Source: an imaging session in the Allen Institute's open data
# VIP cells in visual cortex that grew easier to recruit as the hour went on

Cortical interneurons that make vasoactive intestinal peptide (VIP) are known as cells of the active animal, recruited by running, arousal and reward. Seventeen of them, in the primary visual cortex of one mouse, did something less expected. They stayed nearly silent for the first twenty minutes of a visual task that the mouse performed well, even through runs lasting a minute. They became far more active later, especially after the mouse had given up. When the images finally stopped, two of them switched on and stayed active for five minutes in front of a blank screen.

What changed was how easily they could be recruited, and that change began well before the mouse quit. One reading is that flashing images hold these cells down, while a slowly rising internal drive determines how far they escape.

## The circuit and the experiment

Other work has established that VIP cells mainly inhibit somatostatin interneurons, which in turn inhibit excitatory pyramidal cells. VIP activity can therefore release pyramidal cells from inhibition. Somatostatin cells also inhibit VIP cells, and the two types prefer opposite conditions: weak visual stimuli favour VIP cells and strong ones favour somatostatin cells (Millman and colleagues, eLife 2020). VIP cells are also excited by acetylcholine from the basal forebrain (Alitto and Dan, Frontiers in Systems Neuroscience 2013). They sit where the strength of the visual input meets the state of the animal.

The cells here lay 175 micrometres deep, in layer 2/3 of a 134-day-old male, and carried the calcium indicator GCaMP6f. The mouse was head-fixed on a disc and free to run. For an hour, a natural image flashed for 250 milliseconds every 750 milliseconds, and licking when the image changed earned water. The eight images were very familiar, having been seen in 28 earlier sessions. Two hundred flashes were omitted at random, something the mouse had met in only two earlier sessions. Five minutes of grey screen came before and after the task, and a repeated film closed the recording.

Activity is given as the percentage rise in fluorescence above each cell's resting level, averaged over all 17 cells unless stated otherwise. A large background glow makes these percentages low, so comparisons mean more than absolute values. Five bright cells supply about two thirds of the largest signals, and at least one of the 17 may be a cluster of dendrites. Pupil diameter is given relative to its median while the mouse worked.

## The cells grew more active through the hour

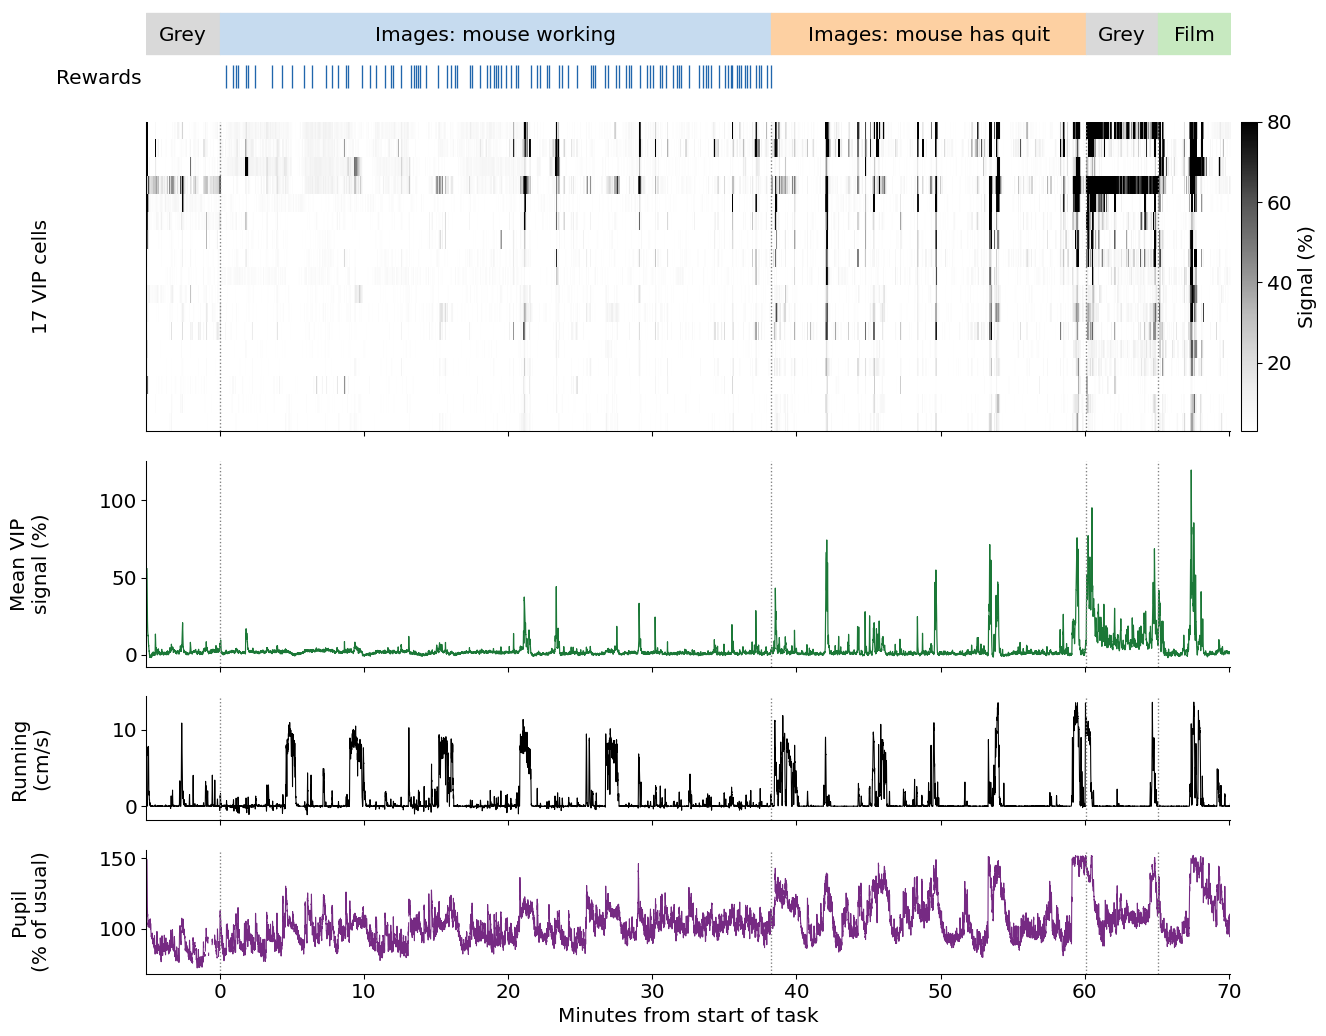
The mouse divided the hour in two. For 38 minutes it licked eagerly, often prematurely, and caught 95 of 112 changes, against 5 of 16 sham changes. It caught 18 of the last 20. Then, having drunk 0.69 millilitres, it stopped and answered none of the remaining 131. It did not become drowsy: it went on running, and its pupil was on average wider than before.

VIP activity came mostly in shared bursts, defined here as periods when the population average exceeded 15%. Bursts filled 0.8% of the working period and 6.4% of the time after quitting, an eightfold difference under the same stream of images. The rise began during the work, from 0.1% of the first twenty minutes to 1.8% of the next eighteen, with no fall in hit rate. The 20 bursts during the images lasted from 1 to 27 seconds, with a median of 2.6, and typically involved about ten cells.

With the mouse still, the population stayed within about 2% of its resting level, both before and after quitting. That level is tracked over ten-minute stretches, however, so it would absorb a slow rise in steady firing. Resting brightness did rise in 14 cells, which could reflect such firing or a drift in focus. What clearly grew was brief, shared activity, as expected of cells moving closer to firing threshold.

## Running alone hardly recruited them

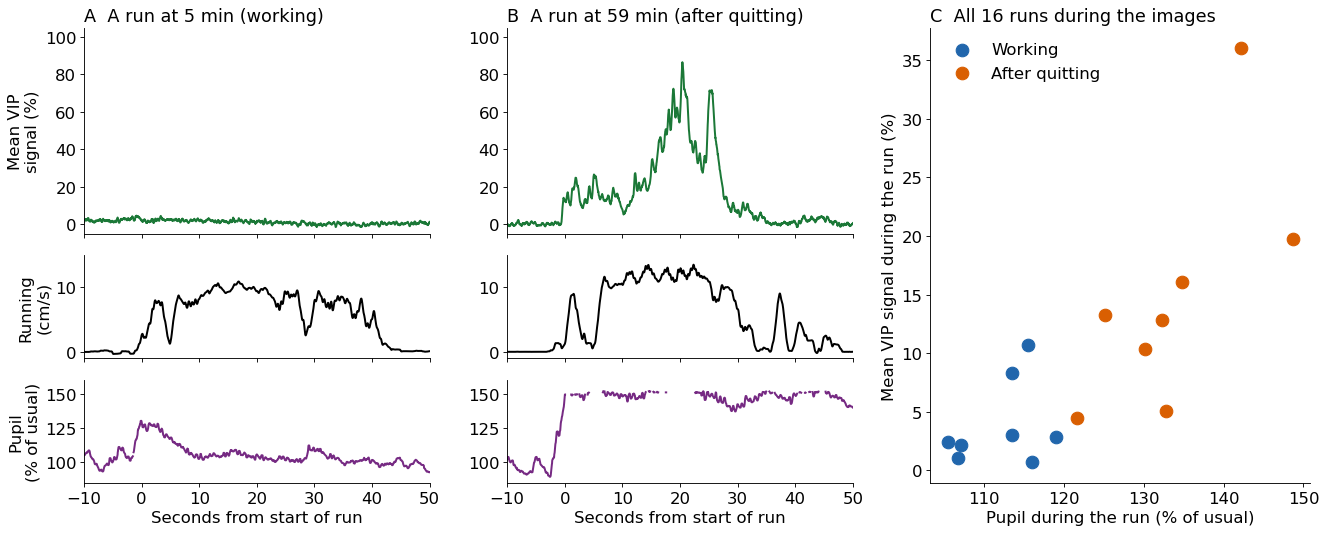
The first three long runs of the task lasted 42 to 63 seconds, and the population averaged only 1.0 to 2.5% during them. Over all running faster than 5 centimetres per second, it averaged 3.9% while the mouse worked and 13.9% after it quit. Mean speeds were similar, at 7.8 and 8.6 centimetres per second. All 17 cells gained more from running in the later period. There was no step at quitting: running gave about 7% in the stretches on either side of it, and 26% in the last ten minutes.

Across the 16 runs, VIP activity bore little relation to mean speed (rank correlation −0.07) but closely followed pupil size (0.79). Speed did matter from second to second after quitting (0.41). The pupil averaged 109% during working runs and 134% during later ones. At matched pupil sizes the late advantage disappeared: between 120 and 130%, the cells reached 6.7% before quitting and 6.1% after, though that comparison rests on only 35 seconds of running. A moderately wide pupil was not sufficient either. In a motionless mouse with a pupil of 110 to 130%, the cells stayed below 2%.

Recruitment was also slow. Most late runs carried the population past the burst level, after delays of about 1 to 13 seconds. Some of the largest bursts came as the mouse slowed or paused. These cells were reporting something looser than the movement of the legs.

A neuromodulatory drive is a plausible cause. Sustained pupil dilation accompanies activity in cholinergic axons in cortex (Reimer and colleagues, Nature Communications 2016), and Alitto and Dan found, in anaesthetised mice, that VIP cells join in mainly when cortical activation is strong. The early runs may have fallen short of that level. There are two reasons for caution. Another study found that cholinergic axons in visual cortex signal running in an all-or-none way (eLife 2024, PMC11281783), which would not explain a graded effect. And pupil size during runs rose so steadily through this session (correlation with time 0.93) that arousal cannot be separated from elapsed time.

## A missing image released the cells together

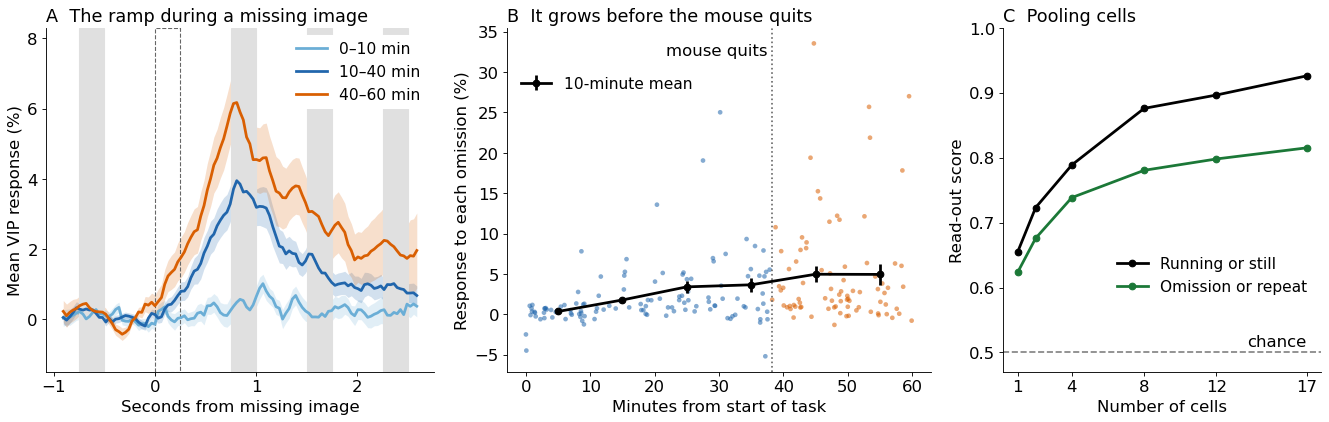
Ordinary flashes barely moved the population, whose average rippled by less than 0.4% over each cycle. When a flash was omitted, the cells climbed through the gap. The ramp reached half height 0.49 seconds after the image was due and peaked at 0.81 seconds, about 60 milliseconds after the next image appeared. Around that peak it averaged 3.3%. All 17 cells rose more than after ordinary flashes, although only nine exceeded 2%. Running speed did not change on average during the gap.

The ramp itself is a known property of VIP cells in mice viewing familiar images (Garrett and colleagues, eLife 2020). Here the cells climbed with no detectable order. The nine strongest reached half height between 0.45 and 0.58 seconds, and their ranking in one half of the omissions did not predict their ranking in the other. Seven turned downward promptly when the next image arrived, and two peaked about 0.2 seconds later.

The smooth average hides an uneven response. Only 44% of omissions lifted the population beyond the range covering 95% of ordinary flashes, and the largest fifth supplied 70% of the summed response. The strong cells tended to succeed or fail together: their responses had a rank correlation of 0.31 across omissions, compared with 0.10 across ordinary flashes. Which image was missing had no clear effect on the population.

Nine of the 20 bursts began within a second of an omission, where about one would be expected by chance. Most of these were simply large ramps, over within three seconds, and the longer ones came when the mouse was already running. An aroused, moving mouse did not need the trigger. In that state, prolonged activity followed 3 of 18 omissions and 18 of 191 ordinary flashes.

The probable mechanism is release from inhibition. Each image would recruit somatostatin cells or other inhibitory neurons, and a longer gap would let that inhibition fade. If escaping VIP cells then suppressed their own inhibitors, a small ramp could occasionally grow into a burst. No prediction of the missing image is required. Electrical recordings in this task likewise found that firing in visual cortex ramps straight through the time of the omitted image, without a separate response to it (Science Advances 2025, PMC12094227).

## The omission response took tens of minutes to appear

In the first ten minutes of the task, the ramp was almost absent, averaging 0.3% over 39 omissions. It reached 1.8% in the next ten minutes, 3.4% in the ten after that, and 4.9% in the final twenty. The share of omissions drawing a clear response rose from 5% at first to between 53 and 62% from the twentieth minute onward, after which further growth was not reliable. Sixteen of the 17 cells responded more at the end than at the start. The exception gave about 2.4% at both times.

It is tempting to attribute this to the mouse quitting, but the timing says otherwise. The growth was already plain within the working period (rank correlation with time 0.38). Once elapsed time was allowed for, quitting added no detectable step. The growth was just as clear when the mouse was still, and pupil size before the omission did not account for it. Running more than doubled the ramp, on top of the trend.

Slow drift of the tissue is a serious rival. With the background glow removed, individual cells ended the task between half and more than twice as bright as they began, which probably inflates the late percentages. However, the ramp still grew about twentyfold relative to each cell's own brightness, and it emerged in two of the three cells that dimmed. One of those had produced a signal of about 200% before the task began, so large events were detectable from the start. The ramp also appeared, from nothing to 0.9%, in the surrounding mesh of VIP fibres, which should depend little on focus. Subtracting all that surrounding fluorescence left the cells' growth intact.

The cause is unknown. The mouse might have been learning about omissions, but the responses to running and to a grey screen grew as well, which favours a general rise in excitability. One guess is that thirst, or the focused state that goes with it, restrains these cells and weakens with every drop of water. Another is that the inhibition evoked by the images wears down over thousands of flashes. Either way, the VIP cells changed gradually while the behaviour changed abruptly.

## When the images stopped, two cells stayed active

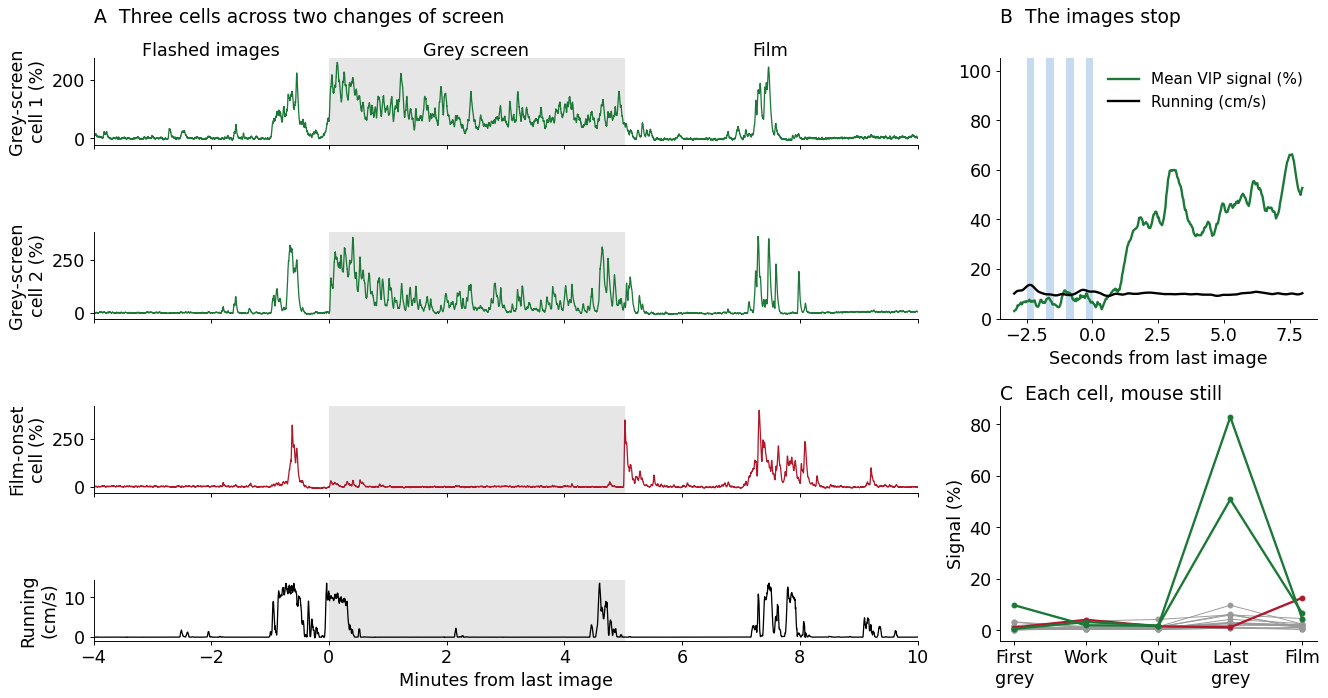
The end of the task was in effect an omission that never ended. The mouse happened to be running, and it held about 10 to 11 centimetres per second across the transition. The population rose from 7% during the last flashes to 30% between one and two seconds after the final image, and to 57% between five and ten seconds. The run had begun only four seconds earlier, so a delayed response to running may have contributed.

Running cannot explain what followed. The mouse stopped, its pupil narrowed, and most cells subsided, but two neighbouring cells remained active for the whole five minutes, one continuously and the other in repeated surges. With the mouse still, they averaged 83% and 51%, compared with about 2% each during the preceding images. At comparable pupil sizes they still gave 81% and 44%. In the fifth minute they were at 85% and 42%, and within about half a minute of the film starting both had returned to rest. The other 15 cells rose much less, to about 4% on average.

These two cells had the largest and third-largest omission ramps. Their ramps may therefore be the opening second of a climb towards this plateau. Five minutes of activity is hard to interpret as surprise, and easier to interpret as steady drive with the visual brake removed.

A blank screen was not sufficient, however. During the identical grey period before the task, the same cells averaged only 10% and about 1%. The pupil was smaller then, at 85% against 107%. The plateau apparently needed both the absence of images and whatever had changed during the hour.

A third cell stayed below 2% on the grey screen while the mouse was still. About 0.3 seconds after the film began, it started climbing and reached nearly 400% within a second. The nine later repeats of that opening drew at most about a third as much. Arousal may have contributed, since the pupil jumped as the film began and nine other cells rose more modestly, including the surging grey-screen cell. Only the continuously active cell clearly fell. Different VIP subtypes or different visual inputs could account for such contrasts. Each transition happened only once.

Visual input did not always hold the cells down. The largest burst of the whole recording, about 120%, came two minutes into the film, as the mouse ran with a very wide pupil, and all three cells took part. Strong arousal may override the brake, or a film may apply less of it than flashes do.

## Reward added almost nothing

Reward activates most VIP cells across the cortex in mice first learning a task (Szadai and colleagues, eLife 2022). These cells, in a well-trained mouse, largely ignored it. Rewarded image changes raised the population by 0.9%, and the rise peaked at about the moment of the first lick. Unrewarded licks came with a similar rise of about half the size. From half a second to 2.5 seconds after water arrived, the population was at baseline (−0.1%, standard error 0.2), although the pupil widened by about 7%. Rewards after the twentieth minute, when omissions were already effective, did no better.

Even the small early rise is uncertain, because the brain shifted with each bout of licking, and allowing for that left only 0.3%. After the mouse quit, the median response to an image change was zero. The late responsiveness therefore did not extend to every unexpected event. A plausible explanation for the missing reward response is that a thoroughly predicted reward no longer triggers the neuromodulatory input thought to drive VIP cells during learning.

## A handful of cells conveyed omissions, but not the picture

A simple read-out, tested on stretches of the session it had not seen, suggests what a downstream neuron could learn from these cells. On a scale where 0.5 is chance and 1 is perfect, a typical single cell distinguished an omission from an ordinary flash with a score of 0.62. Four cells reached 0.74, eight reached 0.78, and all 17 reached 0.82. The best cell alone scored 0.76. Extra cells helped less and less, probably because they tended to fail on the same omissions. The full population scored 0.65 in the first ten minutes and 0.86 after the twentieth.

Running could be told from stillness with a score of 0.65 from one cell, 0.88 from eight and 0.93 from all. Some of this may be mechanical, since running displaced the brain, whose position alone scored 0.95. Image changes were barely detectable, either during the work once movement from licking was allowed for (0.54), or after the mouse stopped (0.52).

The cells said almost nothing about which image was showing. A trace of light from the screen reached the microscope, and with it removed, their flash responses named the image on only 13 to 14% of flashes, against 12.5% by chance. This is what one would expect of cells that share broad modulatory input and receive inhibition pooled over many visual features.

## What this adds up to

In this one mouse, good detection of familiar images coexisted for twenty minutes with almost no visible VIP activity in this patch of cortex. The cells were most active when the animal was strongly aroused, when the images paused, and late in the session. An average over the hour would describe neither their beginning nor their end.

The opposition between VIP and somatostatin cells comes from other studies. Neither somatostatin cells nor neuromodulators were recorded here, and sparse spikes may have gone unseen. That a waning need for water gradually frees VIP cells remains a guess. It predicts that a mouse given its water beforehand would show large omission ramps from the first minute, whereas an explanation based on tiring inhibition predicts the same slow growth regardless of thirst.

